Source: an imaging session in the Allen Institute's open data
# A thin band of fast-motion cells in mouse visual cortex, above a sheet that fast motion suppresses

In the primary visual cortex of this mouse, neurons 40 µm apart in depth respond very differently to fast motion. At 244 µm below the surface, one cell in four prefers stripes that sweep past 8 or 15 times a second. At 283 µm almost none does, and the same stripes push three quarters of the cells below their preceding level of activity.

Much else in this piece of cortex also works by subtraction. Raising contrast turns down about as many cells as it turns up. When the mouse sits still, a strong grating evokes less total activity than a faint one and often tips the whole column into a rhythm of about four beats a second.

## The circuit and the experiment

Signals from the eye pass through the thalamus and enter visual cortex mainly in layer 4. They spread up to layers 2 and 3 and down to layer 5, which sends output to the rest of the brain. Layer 1, at the surface, holds a few inhibitory cells among fibres arriving from elsewhere.

The mouse, a five-month-old male, made a fast calcium indicator, concentrated in cell bodies, in both excitatory and inhibitory neurons. The two classes cannot be told apart here. A two-photon microscope followed 2,281 cells for an hour, in eight planes from 46 to 322 µm deep, each 400 µm across. Activity is given as ΔF/F, the percentage rise in a cell's fluorescence over its baseline.

The mouse had no task and was free to run on a disc. It watched striped gratings drift in eight directions, each for two seconds, with one second of grey in between. The first and third blocks varied contrast from 5% to 80% at a drift rate of 1 Hz. The second and fourth varied the rate from 1 to 15 Hz at 80% contrast. The logged stimulus times ran one second behind the cells' responses, and all times here allow for that. The mouse sat through most of the first half, alternated between sitting and running in the third block, and ran through nearly all of the fourth.

Almost every cell (97%) distinguished among the gratings, and about half responded best at the slowest rate. That fits the known tendency of this cortex to favour slower change than its thalamic input does (Frontiers in Neuroscience, 2020, PMC7477338). The exceptions had a very particular address.

## Fast motion divides the column by depth

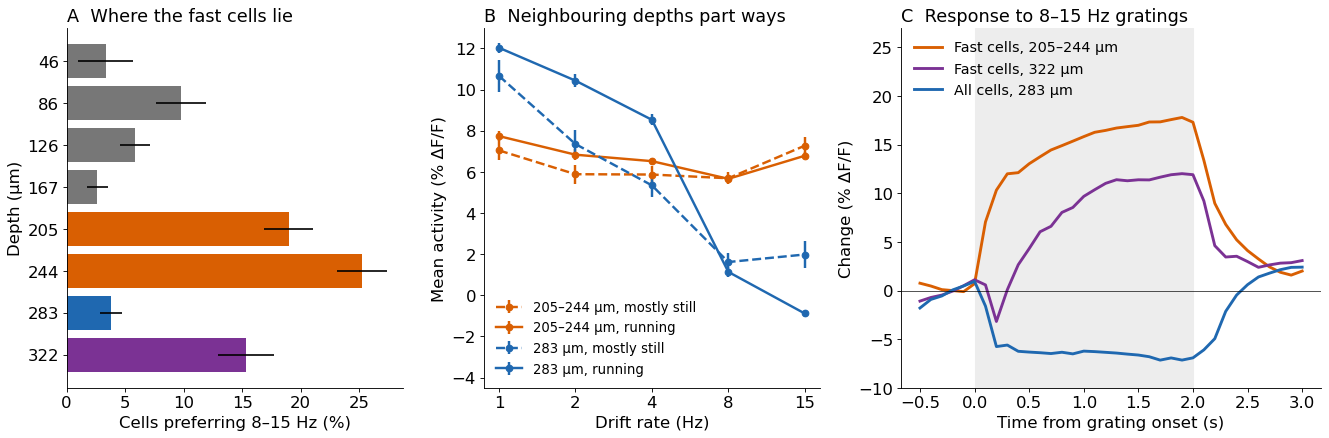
**Fast cells gather in a narrow band.** A fast cell here is one whose best grating drifted at 8 or 15 Hz in both blocks, once with the mouse mostly still and once with it running. Such cells made up 19% of the population at 205 µm and 25% at 244 µm. In the planes immediately above and below, they made up 3% and 4% (panel A). A second concentration, 15%, lay at 322 µm. At 86 µm 10% qualified, but only 6% also rose reliably above their grey-screen level.

Of the 172 fast cells in the main band, 124 responded best at 15 Hz, or 375 degrees of visual angle per second. This was the fastest rate shown, so their true optimum may be higher. They covered all eight directions evenly and were scattered among slow cells. The band was present in every half of the field of view, and it remained when the glow from surrounding tissue was fully subtracted.

Fast cells in the band also responded first, reaching half their peak in a median of 0.20 s. Those at 322 µm dipped at onset and then climbed, taking 0.46 s (panel C). Those above the band took about 0.6 s. The band led both at rest and during running.

The likeliest reading is that the band receives fast signals directly from the thalamus, and that the later fast cells inherit them through cortical connections. Cell bodies were smallest at 244 µm (median 134 µm² in cross-section), nearly as small at 283 µm (142 µm²) and much larger at 322 µm (178 µm²). This suggests that the band is upper layer 4 or its border, that 283 µm is also in layer 4, and that the deepest plane reaches layer 5. These layer names are a guess, since no marker confirmed the boundaries in this animal.

**The sheet just below loses most of its activity.** Cells at 283 µm responded vigorously to slow motion. Their mean activity was 8.1% on a grey screen and 11.4% during 1 Hz gratings. During 8 and 15 Hz gratings it fell to 0.9%. Three quarters of the cells dropped reliably below their level just before the grating, and only 6% rose. The fall was nearly complete within 0.2 s and lasted as long as the stimulus.

During running the steepest change came between 4 and 8 Hz; at rest the decline was more gradual (panel B). Firing inferred from the calcium signal fell by about 60% relative to grey, so the drop is unlikely to be a mere dimming of the background. The sheet was the extreme of a wider effect. Fast gratings suppressed roughly 20–45% of cells at every other depth, and cut inferred firing by 40–50% at 126 and 167 µm. In the band, the fast cells made up for the loss and mean activity stayed level.

Cells that simply failed to follow fast motion would stay at their grey-screen level. These cells lost activity they already had. One plausible mechanism is that fast input recruits inhibitory neurons, which follow high rates well, while the excitation reaching this sheet fades. Withdrawal of steady excitation from other suppressed cells would look the same in a calcium recording.

## Contrast changes which cells are active

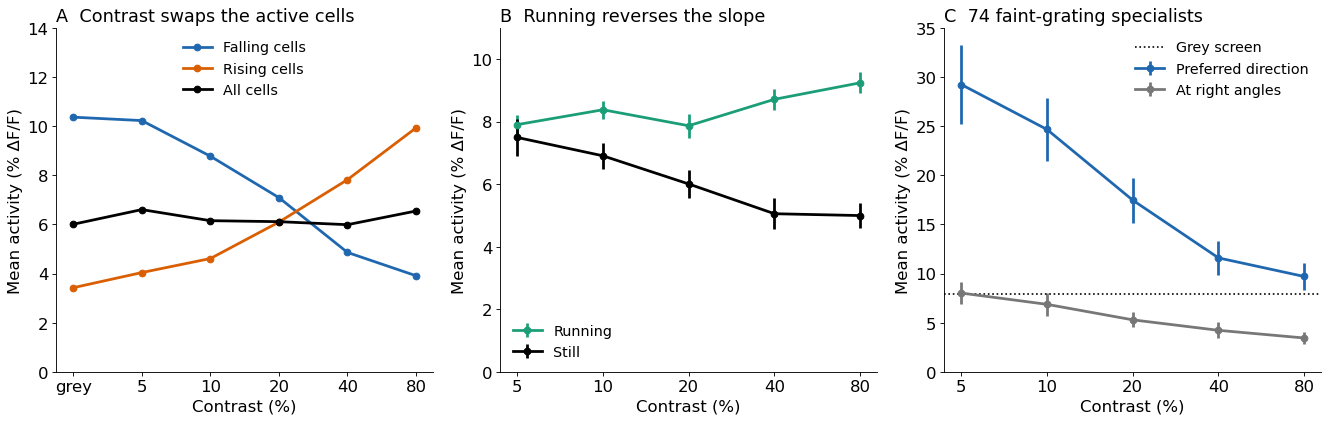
**A sixteenfold rise in contrast left the total almost unchanged.** Averaged over cells and behavioural states, activity was 6.0% on grey, 6.6% at the lowest contrast and 6.5% at the highest. Underneath, two populations traded places. Activity fell with contrast in 21% of cells and rose in 18%, consistently in two blocks that began 34 minutes apart. Only 0.6% of cells switched sides. When cells were sorted in one block and measured in the other, the falling group went from 10.2% to 3.9% and the rising group from 4.0% to 9.9% (panel A).

On average, the falling cells were as active on grey as with a faint grating, so strong patterns mostly removed their ongoing activity. A small set, however, was truly driven by faint patterns. Seventy-four cells identified in the first block later responded to their preferred direction with 29% ΔF/F at 5% contrast. At 80% contrast they gave only 10%, close to their grey-screen level of 8% (panel C). Faint motion was well represented overall. The population pattern identified the direction of a 5% grating on 104 of 108 held-out trials, where guessing would succeed one time in eight.

Other work offers a mechanism. Two classes of inhibitory neuron that suppress each other have opposite contrast preferences: VIP cells favour weak gratings and somatostatin cells favour strong ones (Millman and colleagues, eLife, 2020). Rising contrast may therefore bring in inhibition that only the most strongly driven cells overcome. That study found low-contrast preference most common among pyramidal cells of layers 2 and 3, and this mouse did not show that gradient. Falling cells made up 31% of the few cells at 46 µm, 9–17% at 86–167 µm and 23–29% deeper down. The present count includes inhibitory cells and cells that are merely suppressed, which may explain the difference.

**Contrast lowered the total only at rest.** In the block where the mouse alternated between states, raising contrast lowered mean activity from 7.5% to 5.0% while it sat. The same change raised activity from 7.9% to 9.2% while it ran (panel B). The difference held after allowing for slow drift through the block. Inferred firing showed the fall at rest clearly, but no reliable rise during running. In the first block, spent almost entirely at rest, the decline was weaker, from 5.6% to 4.6%.

Cells driven by a strong grating responded 1.6 to 1.9 times as much during running as at rest, depending on the state in which they were identified. That gain is a familiar result. Here it may be what lets the excited cells make up for the suppressed ones. Arousal signals that strengthen thalamic drive or relieve cortical inhibition are the probable cause, but arousal and movement could not be separated.

## At rest, strong gratings set the column oscillating

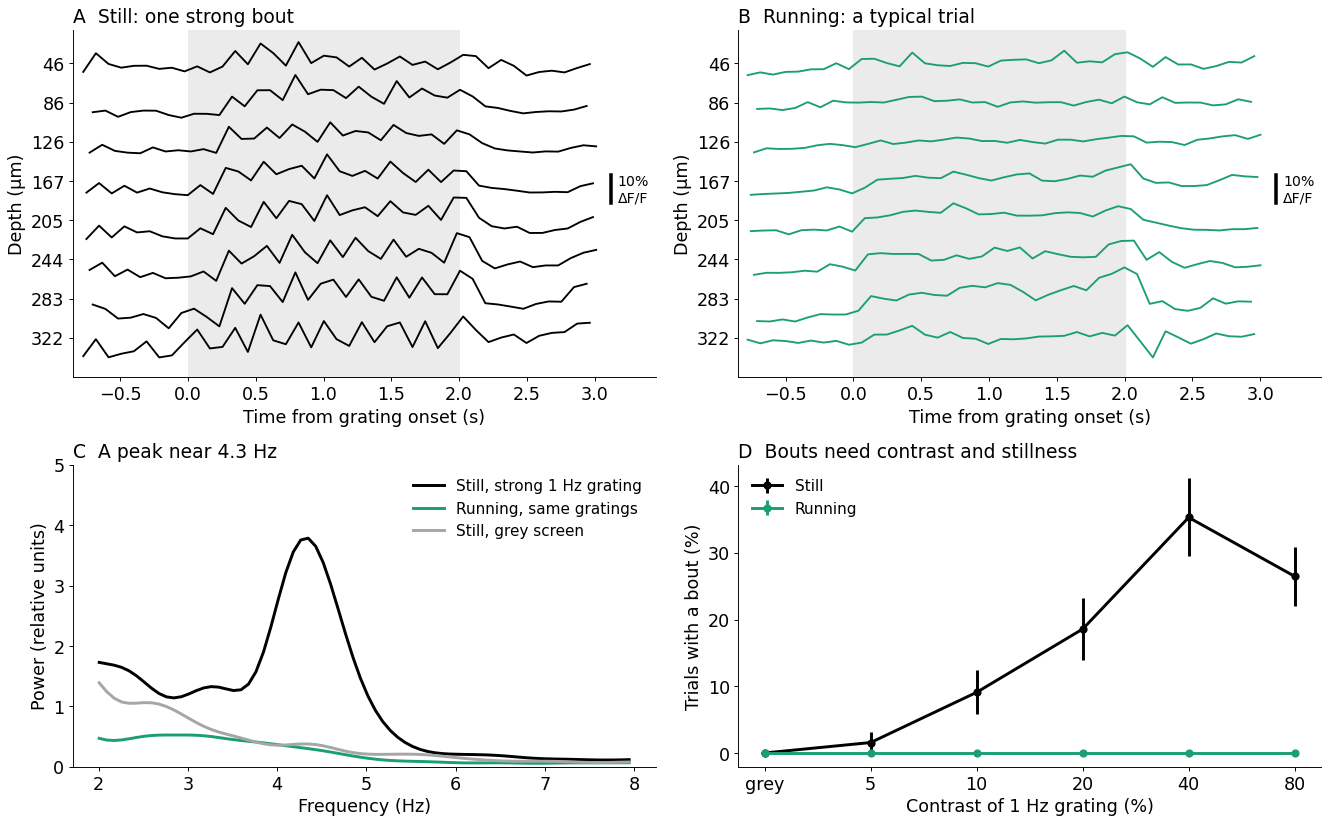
**A 4.3 Hz rhythm needed both a stimulus and a still mouse.** On some trials, cells in all eight planes began to rise and fall together (panel A). By a strict threshold there were 117 sustained bouts, typically lasting 0.9 s, or about four cycles. The rhythm tended to build during the grating and was strongest just after it ended.

With the mouse still, bouts accompanied 51 of 170 slow gratings at 40–80% contrast, but only 1 of 64 at 5% contrast (panel D). None occurred in almost five minutes of sitting before a grey screen. Nor did any occur on the 454 running trials, where activity rang only briefly as the grating ended. Time in the session does not explain this. Within the mixed block, strong gratings produced bouts on 14 of 44 still trials and on none of 64 running trials.

The beat did not copy the stimulus. Gratings at 1, 2 and 4 Hz evoked rhythms of about 4.4, 4.7 and 5.1 Hz, and midway through the two slower gratings the peaks fell at different moments on each trial. Unexpectedly, 8 Hz gratings almost never set off a bout, whereas 15 Hz gratings did on about 30% of still trials. Nearly all cells (94%) followed the rhythm in step, and none ran in opposition. After full subtraction of the surrounding glow, 65% still followed it. Movement of the brain would be expected to brighten some cells and dim others, and would have little reason to depend on contrast.

Cells driven by a strong slow grating responded 24% less on trials with a bout. Yet the population still signalled the correct direction on all 65 bout trials in the contrast blocks, counting every contrast. Nor do the bouts account for the fall of activity with contrast at rest, most of which remained without them.

This resembles the visually evoked 3–5 Hz oscillation that reduces the responsiveness of cortical neurons in awake mice, although that was also seen in aroused animals (Einstein and colleagues, Journal of Neuroscience, 2017). The rhythm has been tied to the loop between thalamus and cortex (Nestvogel and McCormick, Neuron, 2022), but its origin is disputed (Communications Biology, 2026, PMC12894671). Perhaps a strong stimulus sets the resting circuit alternating between inhibition and rebound, and running prevents this. Familiar stimuli are also known to promote a 5 Hz rhythm (Journal of Neuroscience, 2021, PMC8018737), but one session cannot show whether experience contributed here.

## What one grating leaves for the next

**The previous grating shaped the pause more than the next response.** In the resting mouse, activity near the end of the grey gap was 4.1% after a slow grating and 8.9% after a fast one, against about 5.3% on the seven comparable blank trials. The population thus overshot after being suppressed, as expected if cells rebound on release from inhibition. During running the figures were 3.4% and 5.1%, with no overshoot. Little of this carried into the next slow grating. An apparent boost after fast gratings was no longer reliable once slow drift and stimulus differences were allowed for.

Simple adaptation predicts that repetition weakens responses, but it did not. In the drift-rate blocks, driven cells responded about 10% more when the previous grating had moved along the same axis than when it had moved at right angles. The population also still identified the previous direction on 80% of trials at the end of the gap, falling to 26% by 0.6 s into the next grating. Lingering calcium could produce both effects. The repetition advantage came mostly early in the response, shrank in inferred firing and was not evident in the contrast blocks. The safe conclusion is that any direction-specific fatigue was too small to see after one second of grey.

## The first step, and a few unusual cells

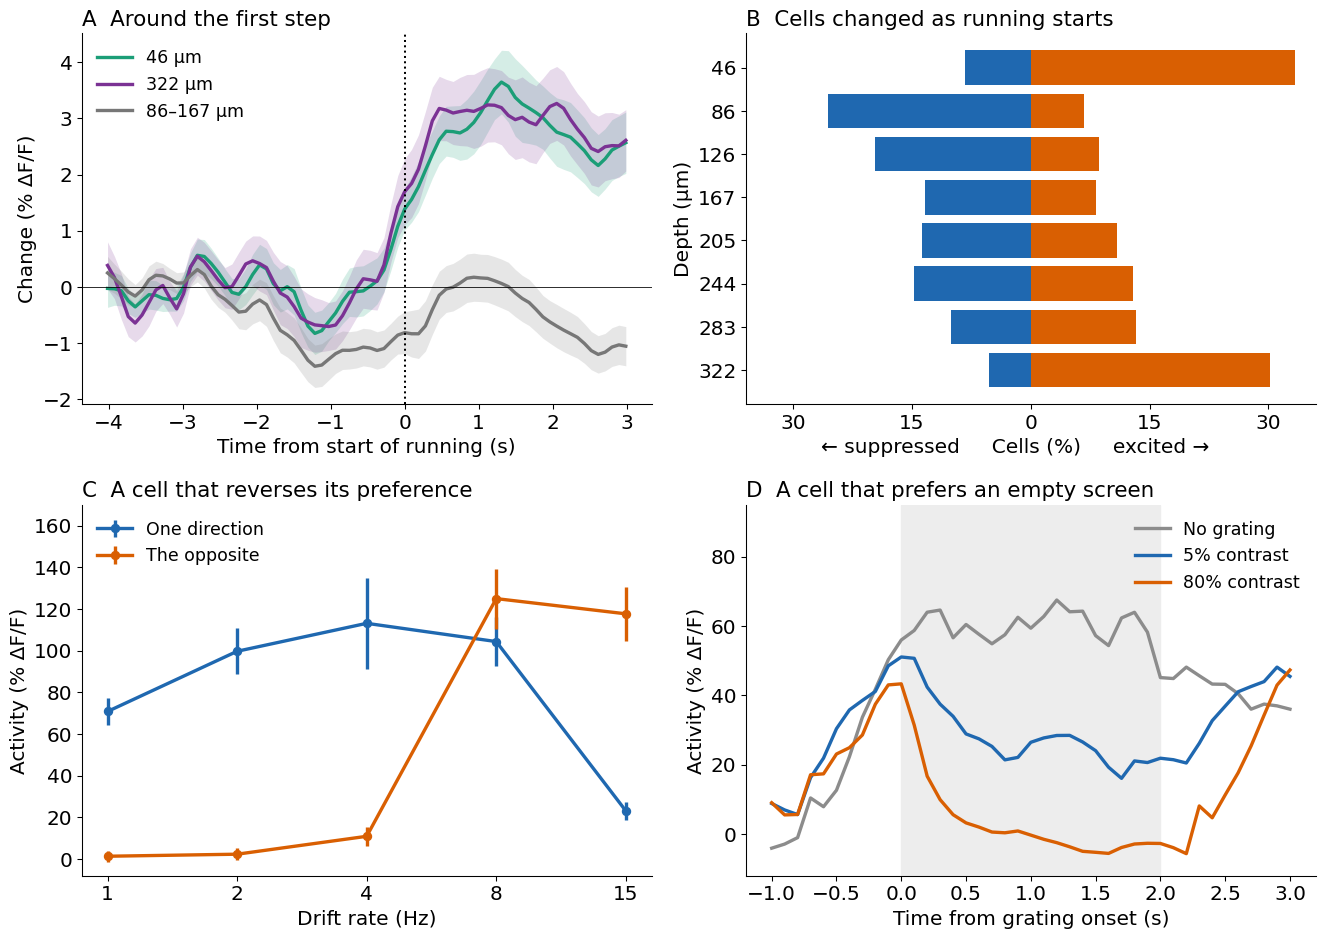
**The top and bottom of the column announced running.** The mouse started from rest 35 times. With the average visual response removed, these starts excited 33% of cells at 46 µm and 30% at 322 µm, but only 7–13% in the six planes between (panel B). At 86 µm, 26% of cells dimmed, though far fewer showed a reliable drop in inferred firing. The top and bottom planes were scanned simultaneously, but leakage between them is an unlikely explanation. Excited cells hardly correlated with their nearest counterpart in the other plane, and they brightened far more than the tissue around them.

The excited cells began rising 0.1–0.2 s before the disc first moved. Ten of the 60 cells at 46 µm were already elevated during roughly the preceding half second, compared with 1% of cells elsewhere. Earlier still, about a second before the step, cells at 86–167 µm dipped by 1.2% ΔF/F (panel A), and those at 205–283 µm dipped just as much. The dip appeared on 24 of the 35 starts and was clearest after long rests, so it is not the fading tail of a previous run. It was noticed after the fact and needs confirming.

Cells at 46 µm lie in layer 1 and are presumably inhibitory. A reasonable guess is that arousal or motor signals reach them and the deep cells first, and that layer 1 then restrains the cells just beneath it. It cannot be the whole account, because the dip spanned most of the column and came before the average rise in layer 1. Unseen changes in posture or pupil size may also precede the step.

**Some cells reversed their preferred direction with speed.** Along one axis of motion, 26 cells reliably favoured one direction at 1–2 Hz and the opposite at 8–15 Hz, whereas 197 kept a reliable preference across both ranges. In only 11 did the best of all eight directions flip exactly. Twenty-three of the 26 lay in the fast band, but so did more than 80% of the consistent cells, so reversal was no speciality of the band. One cell, at 244 µm, responded to opposite directions with 71% and 1% ΔF/F at 1 Hz. At 15 Hz the same directions gave 23% and 118% (panel C). It did so both at rest and during running.

A motion detector that compares two inputs through a fixed delay should reverse once that delay exceeds half a stimulus cycle. This cell's crossover near 8 Hz would imply a delay of about 60 ms. That is a guess, and two overlapping cells with exactly opposite preferences cannot be fully excluded.

Two hand-picked cells in the band signalled absence. One held 60% ΔF/F on an empty screen, lost more than half of that to a 5% grating, and fell silent at high contrast (panel D). It resembles the suppressed-by-contrast cells known from retina and thalamus. The other stayed almost silent during 8 Hz gratings, then leapt to 73% within 0.4 s of their end. It did nothing of the kind after 1 Hz gratings, which makes it an extreme case of the rebound seen across the population.

## What this column suggests

These are measurements from one column in one mouse, with one stripe width, and no cell type or connection was identified. Within those limits, the cortex here was already busy on a grey screen, and stimuli both redistributed and removed that activity. Contrast moved it from one set of cells to another. Fast motion cut the total by about a third, while the band held its level. Strong input produced a sustained rhythm only when the mouse was still. The sharpest open question is whether the fast band and the suppressed sheet beneath it are distinct cell types, and whether the first drives the suppression.

